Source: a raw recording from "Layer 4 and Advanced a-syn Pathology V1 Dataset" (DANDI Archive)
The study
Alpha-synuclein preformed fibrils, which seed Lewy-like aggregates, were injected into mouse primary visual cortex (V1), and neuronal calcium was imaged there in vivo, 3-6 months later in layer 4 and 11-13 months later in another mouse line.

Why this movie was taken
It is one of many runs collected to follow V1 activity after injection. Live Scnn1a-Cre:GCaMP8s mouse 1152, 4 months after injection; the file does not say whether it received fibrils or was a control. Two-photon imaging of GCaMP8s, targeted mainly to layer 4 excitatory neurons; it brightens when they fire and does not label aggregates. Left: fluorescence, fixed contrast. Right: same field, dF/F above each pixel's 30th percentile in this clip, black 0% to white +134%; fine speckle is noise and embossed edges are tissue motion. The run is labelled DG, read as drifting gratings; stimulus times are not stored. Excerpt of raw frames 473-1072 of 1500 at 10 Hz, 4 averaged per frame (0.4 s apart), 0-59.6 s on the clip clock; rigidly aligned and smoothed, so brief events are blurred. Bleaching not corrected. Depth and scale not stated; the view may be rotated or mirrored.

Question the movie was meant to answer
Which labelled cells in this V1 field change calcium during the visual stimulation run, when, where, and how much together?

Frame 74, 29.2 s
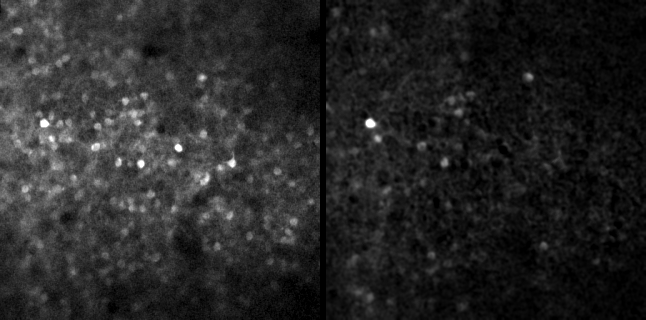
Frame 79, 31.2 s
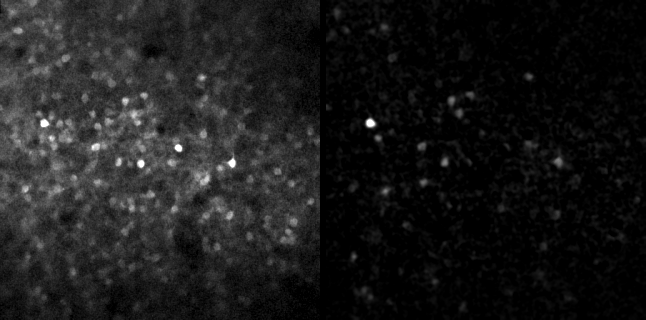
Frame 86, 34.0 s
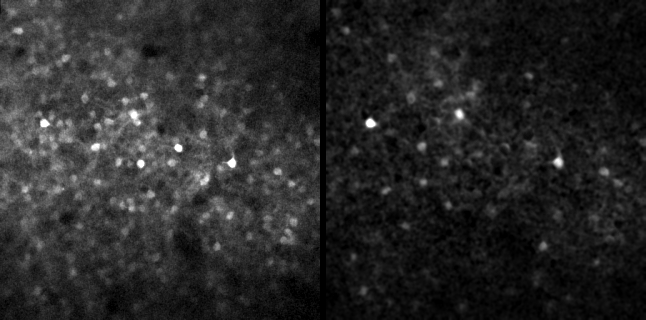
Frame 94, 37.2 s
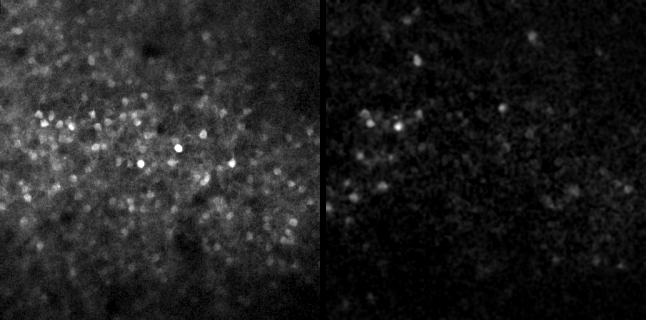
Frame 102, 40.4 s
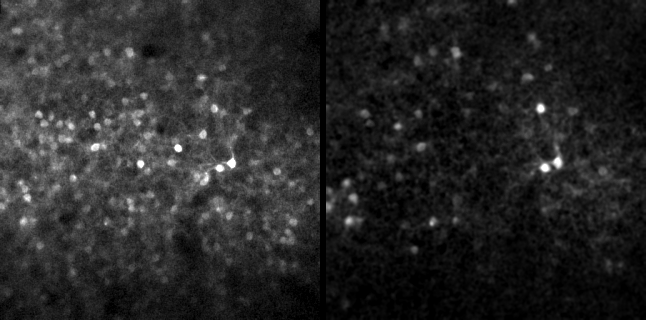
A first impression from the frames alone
A spatially distributed set of layer 4 neurons appears to reassemble a third time at the end, with leaders in a different order. Seen: the side neuron, two group-above-centre somata, the soma beside a steady bright cell and a lower soma are all elevated at 31-32 s, and apparently the same positions are elevated again at 57.6-59.6 s. The return at 48-52 s contains most of them but lacks a clear signal from the soma beside the steady bright cell. So the last return looks closer to the first than the middle one does, which the notes do not say. The side neuron leads at 28 s and 46.4 s, but the above-centre group is already active at 54.4 s before the side neuron returns by 57.2 s. Established: recurring ensembles and repeated stimuli can both re-engage the same V1 cells. Inference: membership is partly conserved while entry order is not, which fits shared drive better than a fixed chain from one leader cell.

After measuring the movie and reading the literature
Two or three cells return, not the group
In this minute of mouse visual cortex, three of 18 cells active at about 30 s faded and brightened again at the end, while most of the late-active cells were either new or already bright since about 48 s, so the same group did not clearly gather a third time.

Not testable here, and needed for the mechanism: stimulus times, behaviour and the full raw run. The tests that could be run mostly went against a third gathering of one set.

What is seen. Layer 4 cells in this field brighten sparsely and for seconds at a time. The side soma is bright near 30, 50 and 58 s, with dips between. The soma beside the steady bright cell is bright in the first and last periods and almost silent in the middle, as the first reader said. These are not motion: shifts are half a pixel or less, and frames correlate at 0.92 or better with the mean image.

How many cells. Of 18 first-period cells, 6 are active in the middle, 5 at the end and 3 in all three. Only 3 fade and then return at the end. Of 30 late cells, 10 carried on from the middle and 16 are new. This corrects my first draft, which called the late group mostly continuous. The upper group also changes: A, active at 31 s, is nearly silent at the end, and its neighbour D, silent at 31 s, is bright.

How alike. Across 179 cells the last period resembles the middle (0.64) more than the first (0.36), and the first resembles the middle by 0.31. The difference of 0.04 between the last two values has an interval of -0.10 to 0.23. Against shifted traces the first-to-last match gives p=0.066, and 0.38 without the tracked cells. A search for drop and return finds nothing here, yet finds it clearly in rec_16239260.

What favours the first reader. The first-to-last match is the highest of 71 pairs at that lag. Scaled per cell it reaches p 0.002-0.004, and p 0.018-0.042 without named cells, with r only about 0.16 and several settings tried. A weak wider return is therefore not excluded.

Order. Side rises by half at 28.0, 46.4 and 57.2 s, but other cells precede it each time. The soma beside the steady cell follows side by 0.8 s at first and precedes it by 1.2 s at the end. That is one swap between two cells. It speaks against side as the sole leader and decides nothing about shared drive.

My account is turnover with a small return. Why the cells return is untested: repeated gratings, behavioural state and ongoing activity all fit. Treatment is unknown, so nothing bears on synuclein. The nearest opened paper, PMC8376248, already describes visual cortex ensembles that recur with only part of their members, in layer 2/3. What remains is a single layer 4 example, so I score it low.

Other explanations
Membership rivals:
1. One partly conserved set that reassembles three times (first reader), about 12%. For: 3 cells active in all periods; r13 top of 71 lag-matched pairs; z-scored p 0.002-0.004. Against: 5 of 18 back at the end, 3.0 expected; an upper soma replaced by its neighbour; 1-3 p=0.38 without the ten tracked cells; drop-and-return search p=1.0.
2. Chance overlap of slow, sparse, independent cells, about 20%. For: p=0.066; overlap p=0.16; search null. Against: lag-matched rank 1 of 71; z-scored 1-3 result.
3. Motion, focus, neuropil or display artefact, about 3%. Against: shifts at most 0.5 px, frame-to-reference r at least 0.92, neuropil factor 0.5-1.0 gives the same result. Small slow focus change not fully excluded.

Cause, a separate question and untested: shared drive by repeated similar gratings or by behavioural state is plausible (layer 4 cells respond widely to gratings, PMC7092962) but no common period was found across movies (strongest 6.8, 2.9, 3.9, 6.2, 2.5, 3.9 s, only three of six above their null). A chain from one leader cell: side is not first in any of the three rises, which speaks against side as the single leader, but one swap of two cells cannot decide between drive and chain.

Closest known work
Nearest: PMC8376248 (opened, passages). Layer 2/3 visual cortex ensembles recur in spontaneous and grating-evoked activity with retained and lost members. Same: only part of the membership returns. Differs: layer 2/3, days to weeks, known stimuli. Left as new: nothing established; at most a single layer 4 example of 3 cells within a minute.
PMC11015011 (opened, passages): repeated population patterns tuned to gratings in V1. Same: shared stimulus re-engages cells. Differs: known stimuli, many repeats.
PMC7092962 (opened, passages): about 90% of layer 4 cells respond to gratings. Differs: no recurrence analysis in the passages read.
PMC8643497 (opened, passages): fibril-seeded mice, raised whisking-related correlation in somatosensory layer 2/3. Differs: area, layer; treatment of this mouse unknown.
PMC10346858 (not opened; abstract): V1 ensembles after learning.

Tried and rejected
Withdrawn after counting: 'most of the late group stayed bright since 48 s' (10 of 30).
Could not be run: alignment to grating times and blanks, all 1500 raw frames, behaviour, treatment group.
Stimulus timing from onset periodicity: no shared period. Motion: rejected. Neuropil scaling: no change. Clipped cells left out (169 of 179 remain): r12 0.16, r13 0.22, r23 0.53, same ranking.
Projection, averaging and excerpting: alternate-frame halves give r12 0.30-0.32, r13 0.35-0.36, r23 0.63-0.64, so single frames do not create it. Four-frame averaging to 0.4 s hides finer order. The per-pixel 30th-percentile baseline of the right panel was not used for the traces, but my own per-cell 30th-percentile baseline can understate activity in cells that are on for most of the clip. The 60 s cut of a 150 s run limits the count to three periods and ends during the last one. Contrast clipping flattens the side and process somata (19% and 46% of pixel-frames).
Positive control for the return search: it detects rec_16239260.

